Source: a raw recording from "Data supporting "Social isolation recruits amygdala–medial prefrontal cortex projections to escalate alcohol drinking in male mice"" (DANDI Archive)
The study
The authors ask how social isolation and the pathway from the basolateral amygdala to the medial prefrontal cortex affect alcohol drinking and neural responses to alcohol and social contact in male mice. Neurons are imaged with a head-mounted miniscope through an implanted GRIN lens.

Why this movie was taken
It is one of many recordings of a cued two-bottle task, here 15% alcohol versus water, before isolation. A freely moving male mouse (Cohort16-M3-2, 149 days old) is imaged in the basolateral amygdala by one-photon fluorescence; GCaMP7f brightens when a neuron is active. Left: background-filtered fluorescence. Right: rise above each pixel's 25th percentile in this clip (a difference, not dF/F). 200 frames, 0 to 59.7 s, about 0.3 s apart, each the average of 3 raw frames. Cue light at 9.8 s (trial 4 of 30) signals about a minute of access to both bottles. Alcohol licks: 1 at 13.0 s, 25 from 30.9 to 34.2 s. Water licks: 1 at 15.7 s, 6 from 55.5 to 57.6 s. The preparers of the clip corrected no motion or bleaching; scale not recorded; the view may be rotated or mirrored. The excerpt was not chosen for what it shows and may be uneventful.

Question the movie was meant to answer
Does the fluorescence of any amygdala neurons change around the cue, alcohol licks or water licks, and if so where and when?

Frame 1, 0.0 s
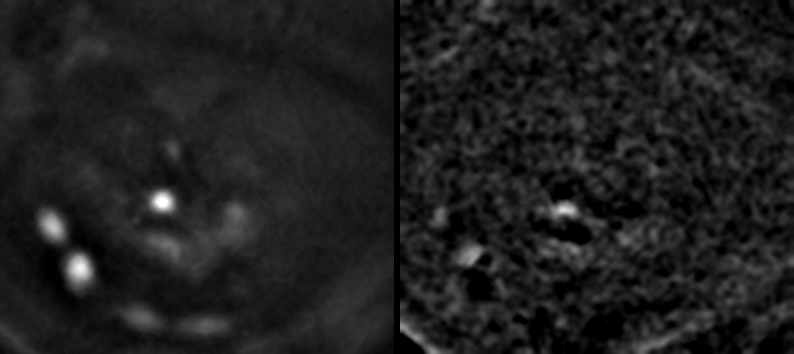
The basolateral amygdala's excitatory projection neurons and local inhibitory interneurons help assign value to cues and outcomes, and some projection neurons carry that information to the medial prefrontal cortex. When a neuron fires, calcium enters through voltage-gated channels and binds GCaMP7f, so its fluorescence rises quickly and then decays more slowly as calcium is cleared. The trial will test whether any of these cells respond to the cue, to alcohol licks or to water licks. The frames alone do not identify cell type or projection target.

The mouse is now almost ten seconds short of the cue, so this is a pre-cue reference. Three compact, probable cell bodies stand out, one alone near the center and two neighbors toward the lens edge, while several dimmer, blurred sources are probably out-of-focus cells or neuropil. Steady brightness mixes indicator level, focus and resting calcium, so it does not show that these three are the most active. In the difference view, the central cell and the lower neighbor show bright crescents beside dark patches, which suggests tissue displacement more than firing; the crescents face different ways, so a simple uniform shift does not fully explain them. No clear calcium transient can be assigned yet.

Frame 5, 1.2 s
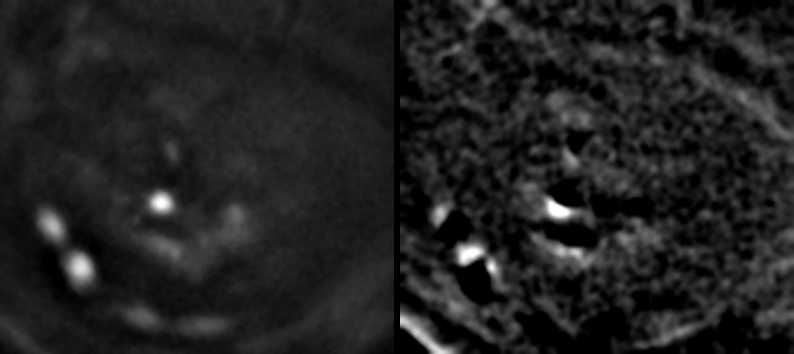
The amygdala tissue appears to shift beneath the lens, with no identifiable burst of firing. Between 0.0 and 0.3 s the crescents on the central cell and the lower edge neighbor strengthen, and the faint small source above the central cell gains its own bright-dark pair. Non-neuronal-looking borders near the lens margin brighten at the same time. The pattern then largely persists to 1.2 s. A calcium rise should brighten a whole soma, whereas these cells gain on one side and lose on the other, and by 1.2 s all three are about 3 to 6% dimmer overall than at the start. A small loss shared by three cells suggests that tilt or a change of depth accompanies the sideways shift.

The central cell sits slightly lower and the edge pair slightly higher than at the start, which supports the earlier idea of non-uniform displacement. Head movement probably flexes or tilts the tissue relative to the lens, though behavior is not visible here. Small transients could still be hidden beneath this motion, and the cue is still more than eight seconds away.

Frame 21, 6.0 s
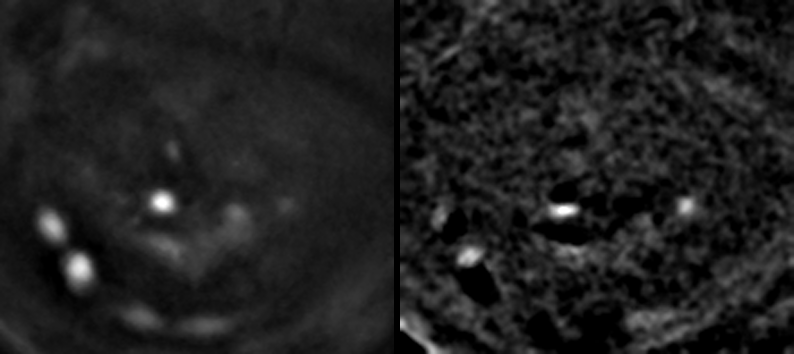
A previously dim amygdala neuron has probably just fired, giving the first credible calcium transient of the clip. A compact, soma-sized spot beyond the blurred source beside the central cell is barely raised at 5.4 s, peaks at 5.7 s and has already lost about a quarter of its rise by 6.0 s; little was distinguishable there at 5.1 s. Unlike the crescents, it brightens as a whole and has no dark partner, as expected when calcium entering during a spike or short burst binds GCaMP7f. A cell moving into focus remains possible, but its neighbors show no matching gain. A fainter elongated glow near the lower lens margin appears in the same step, though structures there are also moving.

The peak comes 4.1 s before the cue, so this activity cannot be a response to it; it may be spontaneous or tied to unseen behavior. Meanwhile the displacement is greatest at about 3.5 to 4.2 s, then weakens at the central cell, the edge neighbors and the lens margin together, so the tissue is probably settling back toward its usual position. The three bright cells show no clear firing.

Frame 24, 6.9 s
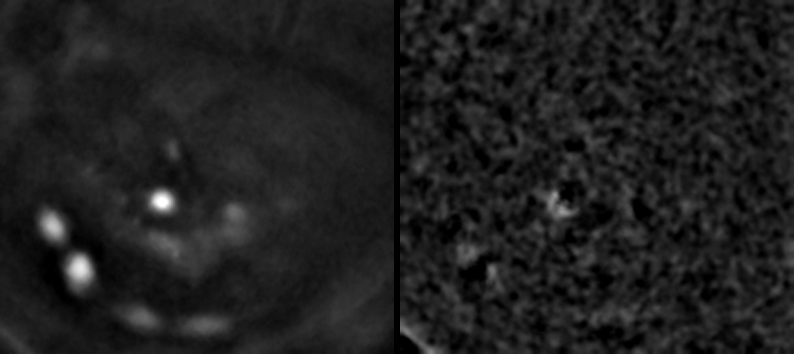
The neuron that peaked at 5.7 s is probably clearing its calcium, which strengthens the earlier reading of a brief burst of firing. Its soma dims step by step from 6.0 s, has lost half its rise by 6.6 s, about 0.9 s after the peak, and has almost merged into background by 6.9 s. A fall over several hundred milliseconds suits GCaMP7f releasing calcium as pumps and buffers lower it, with no sign of renewed firing.

The tissue settles over the same period, so a change in focus is not excluded, but the timing differs. The soma has already faded at 6.3 s, when the displacement crescents are still strong, and remains visible at 6.6 s after they have largely collapsed. By 6.9 s only weak, reoriented crescents remain at the central cell and lower edge neighbor, so the tissue is probably near its usual position. Those bright cells show no whole-soma rise. With the cue 2.9 s away, the field offers a quieter baseline.

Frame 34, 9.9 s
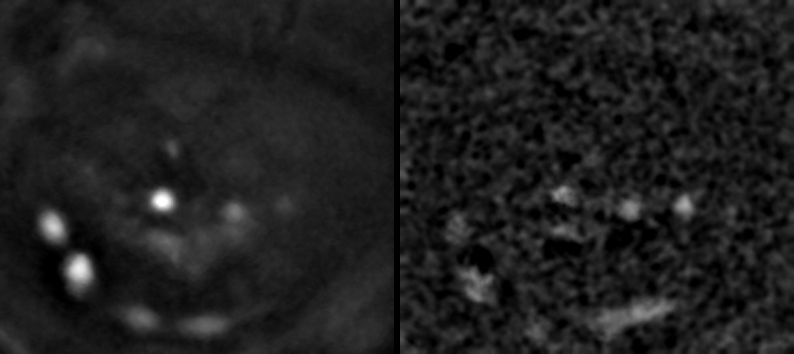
The outlying amygdala neuron that probably fired near 5.7 s appears to become active again, this time for longer. Its compact spot is faint at 7.8 s, clear by 8.4 s and still elevated at 9.9 s. That outlasts the earlier transient, so repeated spiking probably keeps refilling the soma with calcium. An elongated source near the lower lens margin also rises by 8.4 s, first peaks at 8.7 s and is broader at 9.9 s. Lens aberrations blur and distort cells toward the edge of the field (PMC12048154), so it could be an out-of-focus cell or neuropil rather than one resolved soma.

Both signals persist at 9.3 s, when the displacement crescents nearly vanish, which favors calcium over motion. Both also begin more than a second before the cue at 9.8 s, so the cue cannot have started them.

The upper part of the blurred source beside the central cell brightens too, beginning at about 9.6 s, with a dark patch below it by 9.9 s. The central cell and lower edge neighbor shift in the same step, so renewed tissue movement probably contributes, and this rise is not clearly a reaction to the cue. Just after cue onset, no cue response can yet be claimed.

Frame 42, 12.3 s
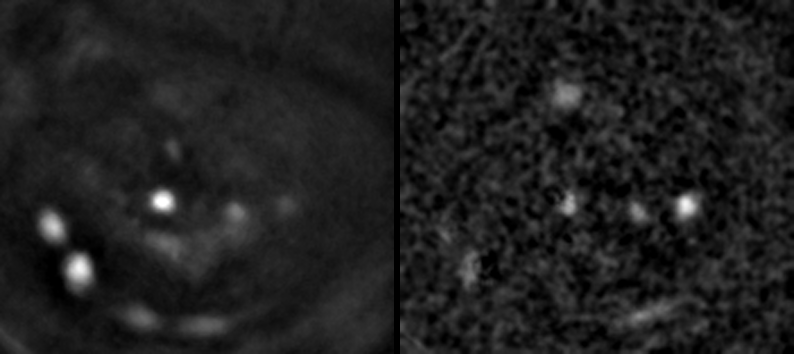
The outlying neuron fires harder after the cue. Its soma, already raised at 9.9 s, brightens sharply between 10.8 and 11.1 s, stays high through 12.0 s and has eased only slightly by 12.3 s. The displacement crescents mostly collapse by 12.0 s while this soma stays bright, so motion cannot account for it; renewed spiking is probably adding calcium faster than it is cleared. The step comes about 1.3 s after cue onset and before the first alcohol lick at 13.0 s. It could reflect the cue, the approach to the bottles or a continuation of the pre-cue activity, and one trial cannot separate these.

The upper part of the source beside the central cell steps up in the same frame, peaks at 11.4 s and more than halves by 12.0 s as the crescents collapse, so movement supplied part of its gain. A compact spot remains there at 12.0 and 12.3 s, after the central cell has moved back past its earlier position, so some firing in that cell is also likely. The elongated marginal source stays raised through 11.7 s and weakens by 12.3 s, roughly following the outlying neuron.

At 12.3 s a broad, soft source appears well beyond the central cell with no dark partner, possibly a deeper neuron starting to fire; later frames must confirm it.

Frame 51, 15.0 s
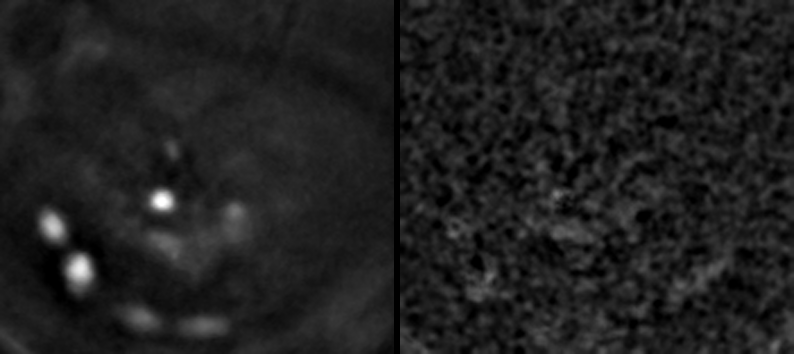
The second, softer source confirms itself as a probable active neuron. It brightens to a peak at 12.6 s, drops by 13.2 s, then fades slowly, still visible at 14.4 s and gone by 15.0 s. That fast rise and slower fall fits a short burst followed by calcium clearance, and its blurred outline suggests a cell deeper than the focal plane.

The outlying neuron is already declining as this one peaks. It dims from 12.3 s, holds at about half its maximum from 12.9 to 13.5 s, then falls again and is lost by about 14.7 s, so its firing has probably slowed, with a few further spikes, and then stopped. The two cells reach their maxima about 0.9 s apart, while the weak residual motion signal at the bright cells does not follow either time course.

The single alcohol lick at 13.0 s falls during both declines, and no cell shows a clear new rise afterward; the outlying neuron's pause in its decline is too slight to count as one. Both neurons peaked after the cue but before that lick, so cue or approach remain candidates, and one lick is a weak test of an alcohol response. By 15.0 s the field is near baseline.

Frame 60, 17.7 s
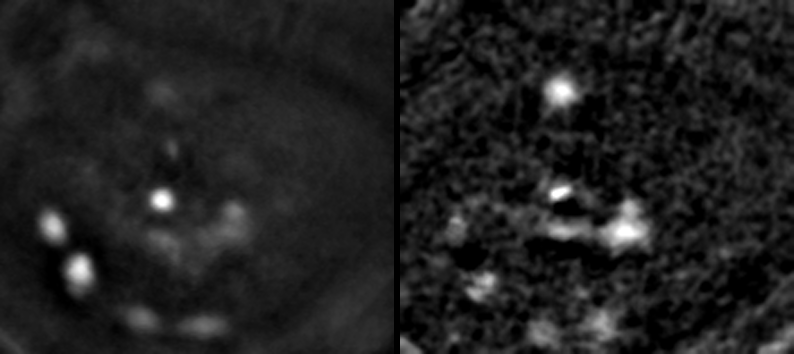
Two probable amygdala neurons fire well after the single water lick. That lick at 15.7 s brings no visible response: the field stays at baseline from 15.6 through 16.8 s. By 17.4 s a soft, round source beyond the small faint one near the central cell has brightened as a whole, and it is brighter still at 17.7 s. It has no dark partner, so spiking is probably loading the soma with calcium; it may be the soft source that peaked at 12.6 s.

The tissue also shifts again, giving the central cell and lower edge neighbor renewed bright-dark pairs. The blurred source beside the central cell is only modestly raised at 17.4 s, but its lower part brightens sharply by 17.7 s while the central pair changes little. That favors added calcium there, though movement probably contributes.

The rise comes 1.1 to 1.7 s after the lick, with no lick recorded during it. It could be linked to movement between bottles, a delayed response or spontaneous firing.

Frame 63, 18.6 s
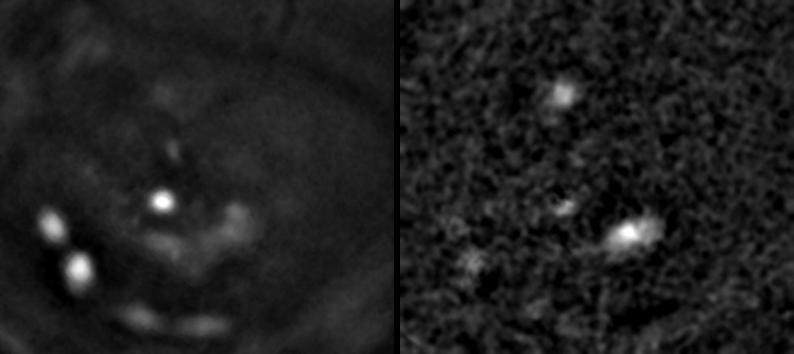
The blurred source beside the central cell now looks like a genuinely active neuron, or a few overlapping ones, which settles much of the doubt left at 17.7 s. As the tissue relaxes, the bright-dark pair at the central cell and the band below it weaken at 18.0 s and are nearly gone by 18.3 s. The source's upper lobe fades with them, so that part was probably displacement, but its lower part stays bright through 18.6 s. Spiking there has probably continued, or has loaded enough calcium to outlast the movement. Its elongated, soft outline could be an out-of-focus soma with neuropil or two neighboring cells.

The soft round source beyond the central cell dims gradually from 17.7 to 18.6 s but remains visible, as expected when firing slows and calcium is cleared. Its slower decline than the motion signal supports a real transient. No lick occurs here, so neither signal can be tied to fluid contact at that moment.

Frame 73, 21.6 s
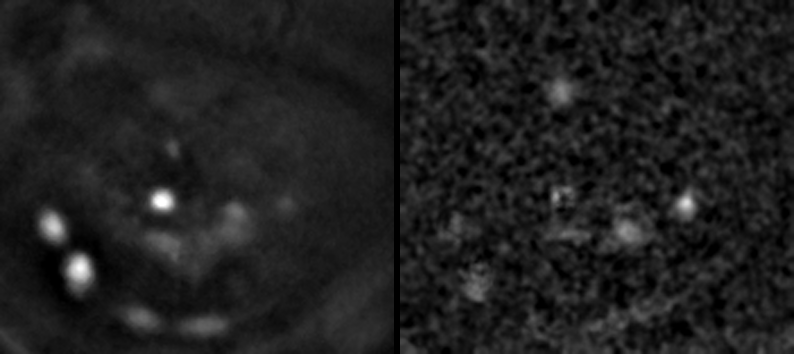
The outlying amygdala neuron probably fires again just as the two earlier signals subside. Its compact soma is absent at 21.0 s but stands out at 21.6 s, in what appears to be the same place as its earlier transients beyond the blurred source. It brightens as a whole with no dark partner, after the displacement seen at 20.1 to 20.7 s has collapsed, so calcium entry fits better than motion.

The source beside the central cell falls quickly from 18.6 to 19.5 s, to about half its peak, then declines only slowly, to nearly 40% at 21.6 s. The soft round source also fades, with a small new rise at 19.8 s when displacement is slight, and is still visible about four seconds after it first brightened. GCaMP7f can lose half its signal within about 0.3 s (277 ms in fly visual neurons, PMC10060165), so both cells probably keep spiking at a reduced rate, although slow clearance after a strong burst could contribute.

No lick is recorded in this interval, and the next alcohol bout is over nine seconds away. The outlying neuron's recurrence here and before the cue suggests its activity does not require either event.

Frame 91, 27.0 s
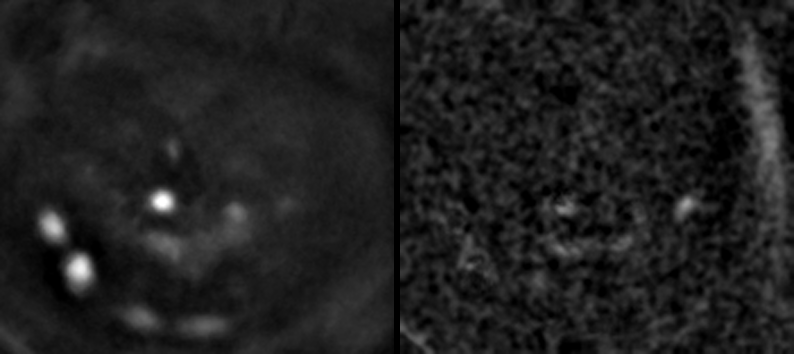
The outlying neuron keeps firing in bouts, while the two cells that had lingered fall silent. Its soma climbs further from 21.6 to a peak at 21.9 s, falls by more than half by 22.5 s, then brightens again to peaks at 23.7 and 26.1 s, with a modest level between them, and has dropped to about half by 27.0 s. It never returns to baseline. Three bursts roughly two seconds apart probably reload the soma with calcium, with scattered spikes holding up the level between them. The bright cells show no matching whole-soma rise, so a focus shift is unlikely to explain it. The elongated source near the lower lens margin is weakly raised from about 21.3 s, most clearly at 23.7 s, and fades by 27.0 s.

The soft round source is faint at 22.5 s and lost by 23.7 s, and the source beside the central cell fades to near baseline by 27.0 s, apart from a small spot at its upper lobe at 26.1 s.

The long band that appears at 27.0 s lies along a different stretch of the lens margin, beyond the outlying neuron. It is far larger than a soma and is probably tissue or optical movement. No licks occur here, and the 26.1 s peak precedes the alcohol bout by 4.8 s, so it cannot be a response to that drinking.

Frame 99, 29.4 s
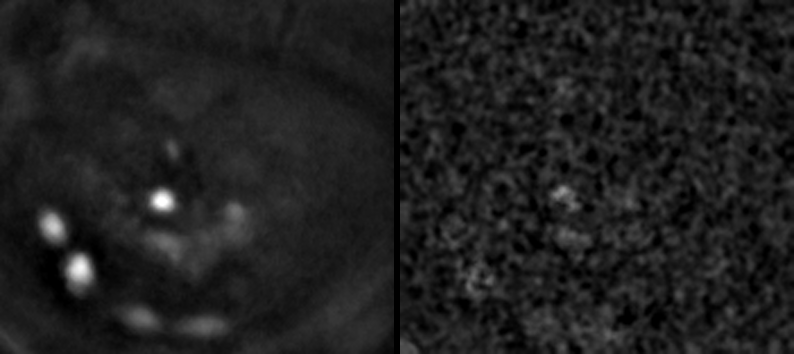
The outlying neuron stops its latest bout, leaving the visible amygdala cells quiet just before the mouse drinks. Its soma is still raised at 27.0 and 27.3 s, is weaker by 27.9 s, faint at 28.2 s and lost by 28.5 s. It stays dark through 29.4 s, the first full return to baseline since about 21.6 s. Firing has probably paused, letting pumps and buffers bring calcium down and unload GCaMP7f.

The long band along the lens margin beyond this neuron more than halves by 27.6 s and is nearly gone by 28.2 s, while the soma fades more gradually and the bright cells hold steady. The two therefore probably have separate causes, and the band's size and abrupt loss still favor tissue or optical movement over firing.

The bright cells show only weak, shifting speckle, which is probably noise that grows with brightness plus slight motion, not transients. The soft source's place carries at most a faint glow from about 28.5 s, with no distinct rise. With 1.5 s left before the 25-lick alcohol bout and no sign of a clear anticipatory burst, this is a usable baseline for testing a drinking response.

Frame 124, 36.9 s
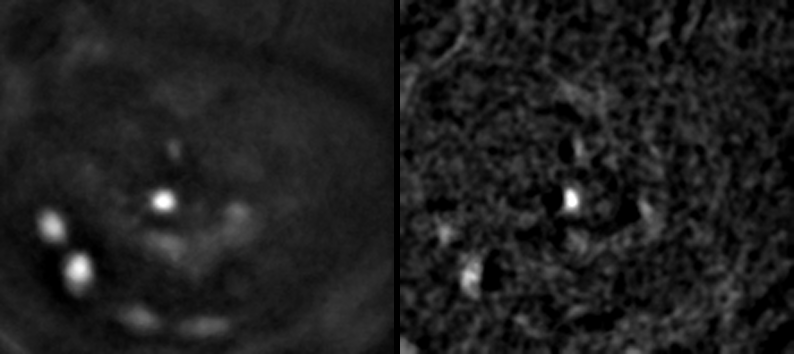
No amygdala neuron in view shows a clear calcium transient during the 25-lick alcohol bout. The outlying neuron, silent since 28.5 s, stays at baseline in every frame from 30.9 to 34.2 s, and the soft source is if anything slightly dimmer than just before. The tissue does shift, already by 30.6 s, just before the first lick, probably as the mouse moves its head to drink. The central cell and lower edge neighbor then gain on opposite sides, again indicating non-uniform displacement. The upper edge neighbor brightens slightly at 30.9 s, in step with the first lick, and stays raised through the bout. The displacement of the other two bright cells largely accounts for that gain, so it is weak evidence of firing.

After drinking ends at 34.2 s, the soft source beyond the small faint one probably fires: not distinct at 34.8 s, it rises at 35.1 s and peaks without a dark partner at 35.4 s, about 1.2 s after the last lick, in what looks like the place active at 17.4 s. The rise is roughly half the size of that earlier one. It then weakens and is streaked by 36.9 s as displacement strengthens. Both episodes follow licking by roughly a second or more, so activity on leaving the bottle is possible, but two cases cannot exclude coincidence.

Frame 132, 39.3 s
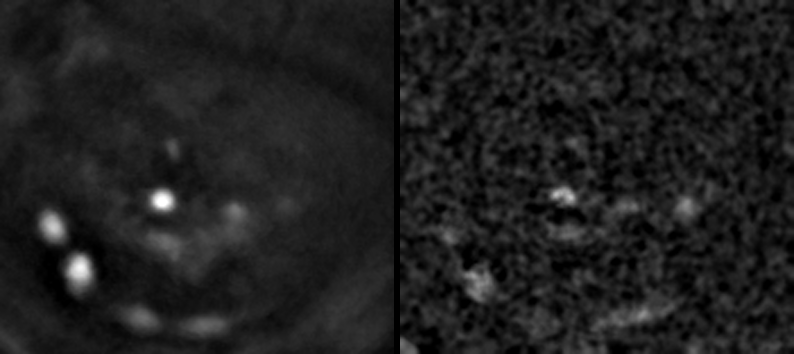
The outlying neuron probably starts firing again after about ten seconds with no clear activity. Its soma is barely detectable at 39.0 s and stands out in both views by 39.3 s, brightening as a whole with no dark partner, as expected when spikes let calcium in. The tissue shifts in the same step, and the central cell's bright-dark pair rotates. A focus change could therefore contribute, although the faint rise at 39.0 s comes before that rotation.

The elongated source near the lower lens margin brightens in the same step. It is the source that rose with this neuron around the cue, not the long band seen at 27.0 s, which lies elsewhere on the margin. Its recurrent company suggests an out-of-focus cell or neuropil with related activity, though shared movement is not excluded.

The soft source beyond the small faint one lingers unevenly through 38.4 s and is lost by 39.0 s, so its firing has probably tapered off. The new activity begins about five seconds after the last alcohol lick, too late to link directly to drinking and consistent with this cell's recurrent bouts.

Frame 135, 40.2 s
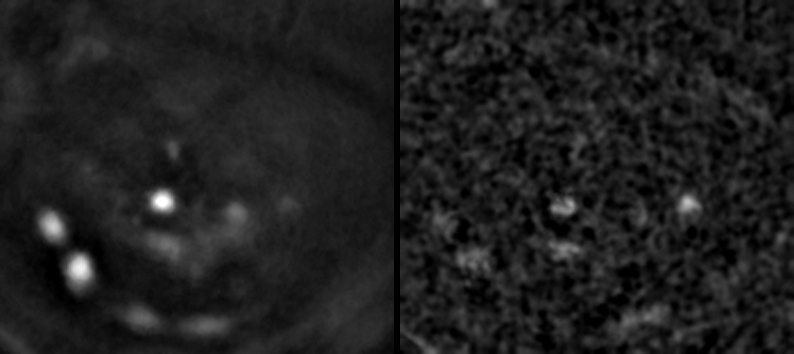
The outlying neuron's new bout now looks like real firing, because its calcium outlasts the tissue movement that left the onset at 39.3 s uncertain. Its soma brightens sharply to a compact peak at 39.6 s, drops at 39.9 s and is still clearly raised at 40.2 s. Over the same frames the lower edge neighbor's gain mostly fades, and the central cell's bright side weakens and shifts downward, so the tissue is probably settling. A focus change shared across the field should have faded with them. The rise within about 0.6 s suggests a burst, and the slower fall suggests calcium clearance, perhaps with a few further spikes.

The elongated source near the lower lens margin also peaks at 39.6 s and falls to a little over half by 40.2 s, much as the soma falls to about two thirds. The two therefore rise and decay almost together here. That fits shared neural drive to an out-of-focus cell or neuropil, or a common behavioral trigger; both are guesses.

No lick occurs here, so this bout cannot be tied to fluid contact.

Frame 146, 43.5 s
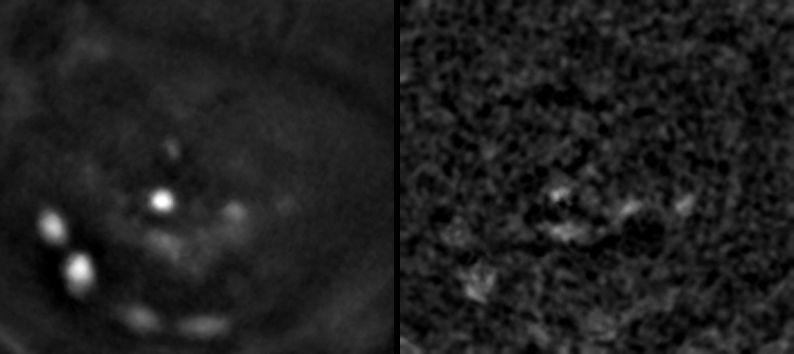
The outlying neuron probably keeps spiking for more than three seconds, making this a sustained bout rather than the single burst with slow clearance suggested at 40.2 s. Its soma stays compact and raised through 42.9 s with no steady decline, so new calcium entry is probably balancing removal.

The tissue moves independently of it. From 40.8 s, strengthening crescents show the central cell and lower edge neighbor shifting toward each other, most strongly at 42.3 to 42.9 s, which suggests tilt, compression or an axial shift. The outlying soma barely changes meanwhile, which argues against motion as its source.

By 43.5 s those crescents have largely collapsed and the outlying soma is weaker and stretched. Firing may be easing, but the simultaneous shift could account for part of the drop. The source beside the central cell brightens only at its upper lobe, above a dark patch, so displacement is likelier than firing there. No lick occurs in this interval, so this bout continues without recorded fluid contact.

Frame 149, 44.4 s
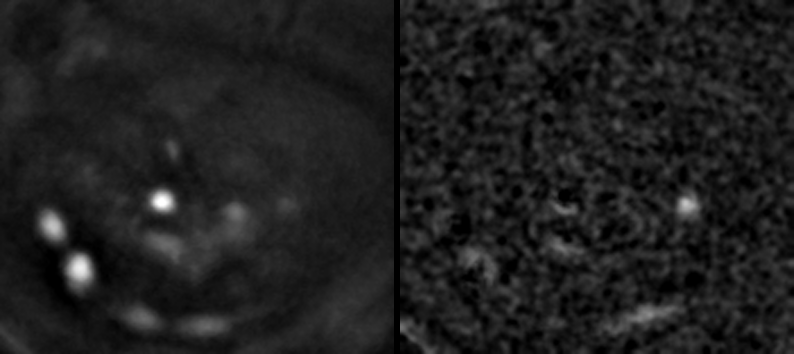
The outlying neuron resumes stronger firing, so its bout has not ended and now spans more than five seconds. Its soma is still weak but compact again at 43.8 s, then brightens as a whole at 44.1 s and stays high at 44.4 s. The rise comes while the displacement pattern is nearly absent, so renewed spiking and calcium entry explain it better than motion. The dip at 43.5 to 43.8 s, read earlier as possible easing, was probably only a lull, partly blurred by the shift.

The source beside the central cell loses its upper-lobe gain by 44.1 s as the tissue settles, supporting displacement there. At 44.4 s, new weak crescents at the central cell and lower edge neighbor point to another small movement. The elongated source near the lower lens margin brightens in that frame too, one step after the soma. Its lag shows that it is not simply stray light from that soma, but leaves open whether calcium or the small movement raised it. No lick occurs here, so this activity continues without recorded fluid contact.

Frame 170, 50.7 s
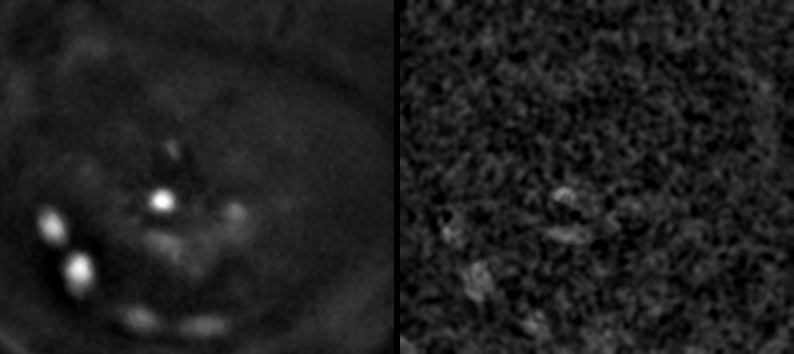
The outlying neuron ends its longest bout of the clip, after about ten seconds of repeated firing. Its soma stays raised from 44.4 to 48.9 s, with a dip at 45.0 s and a sharp burst at 46.8 s that matches its post-cue maximum and halves within about a second. Fresh calcium entry probably keeps offsetting clearance until then. It fades from 49.2 s and is close to background by 50.7 s, as expected once spiking stops and GCaMP7f unloads.

The central cell and lower edge neighbor again shift toward each other, most strongly at 48.6 s, while the outlying soma hardly changes, so displacement is not producing its signal. The elongated source near the lower lens margin peaks at 45.0 s, when the soma dips, is low during the 46.8 s burst's decay, and rises briefly at 49.8 s as the soma fades. It is therefore related to this neuron's bouts without following it spike for spike, as a separate out-of-focus source could be. The source beside the central cell rises slightly and fades with the crescents, so movement is likelier there.

The bout starts and stops without a recorded lick, leaving a quiet field nearly five seconds before the water bout.

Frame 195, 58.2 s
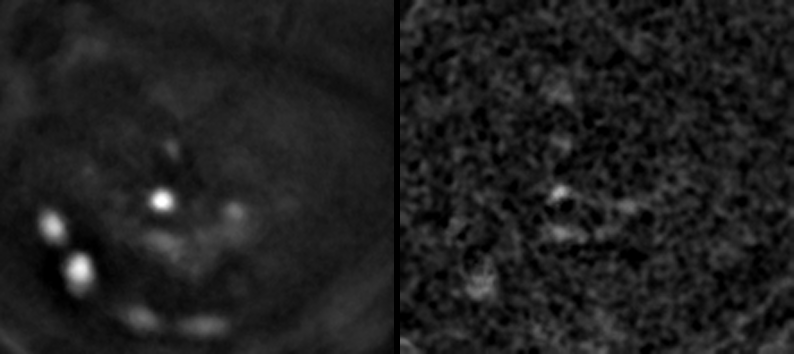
The outlying neuron fires a short bout before the water licks, then falls quiet as drinking begins. Its compact soma is absent at 53.1 s, rises from 53.4 s to a broad peak at 54.6 s and is nearly lost by 55.5 s, the time of the first lick. The central cell's crescents are as strong at 55.5 and 55.8 s as at 54.6 s, so displacement alone does not explain the soma's rise and fall. The rise starts about 2 s before the first lick, so it could accompany the approach or be another spontaneous bout. The elongated source near the lower lens margin steps up with it at 53.4 s, and the soft source beyond the small faint one brightens weakly then too, before any water lick.

During licking no cell shows a strong transient. The soft source brightens weakly at 55.8 to 56.1 s, just after the first lick, and persists at 56.1 s although the crescents have collapsed, so a few spikes are possible. The outlying neuron stays near baseline. At 57.0 s the crescents almost vanish, so licking need not keep the tissue displaced.

By 58.2 s displacement returns weakly. The soft source is slightly raised, but no more than at 55.8 s, so a post-lick response is not established.

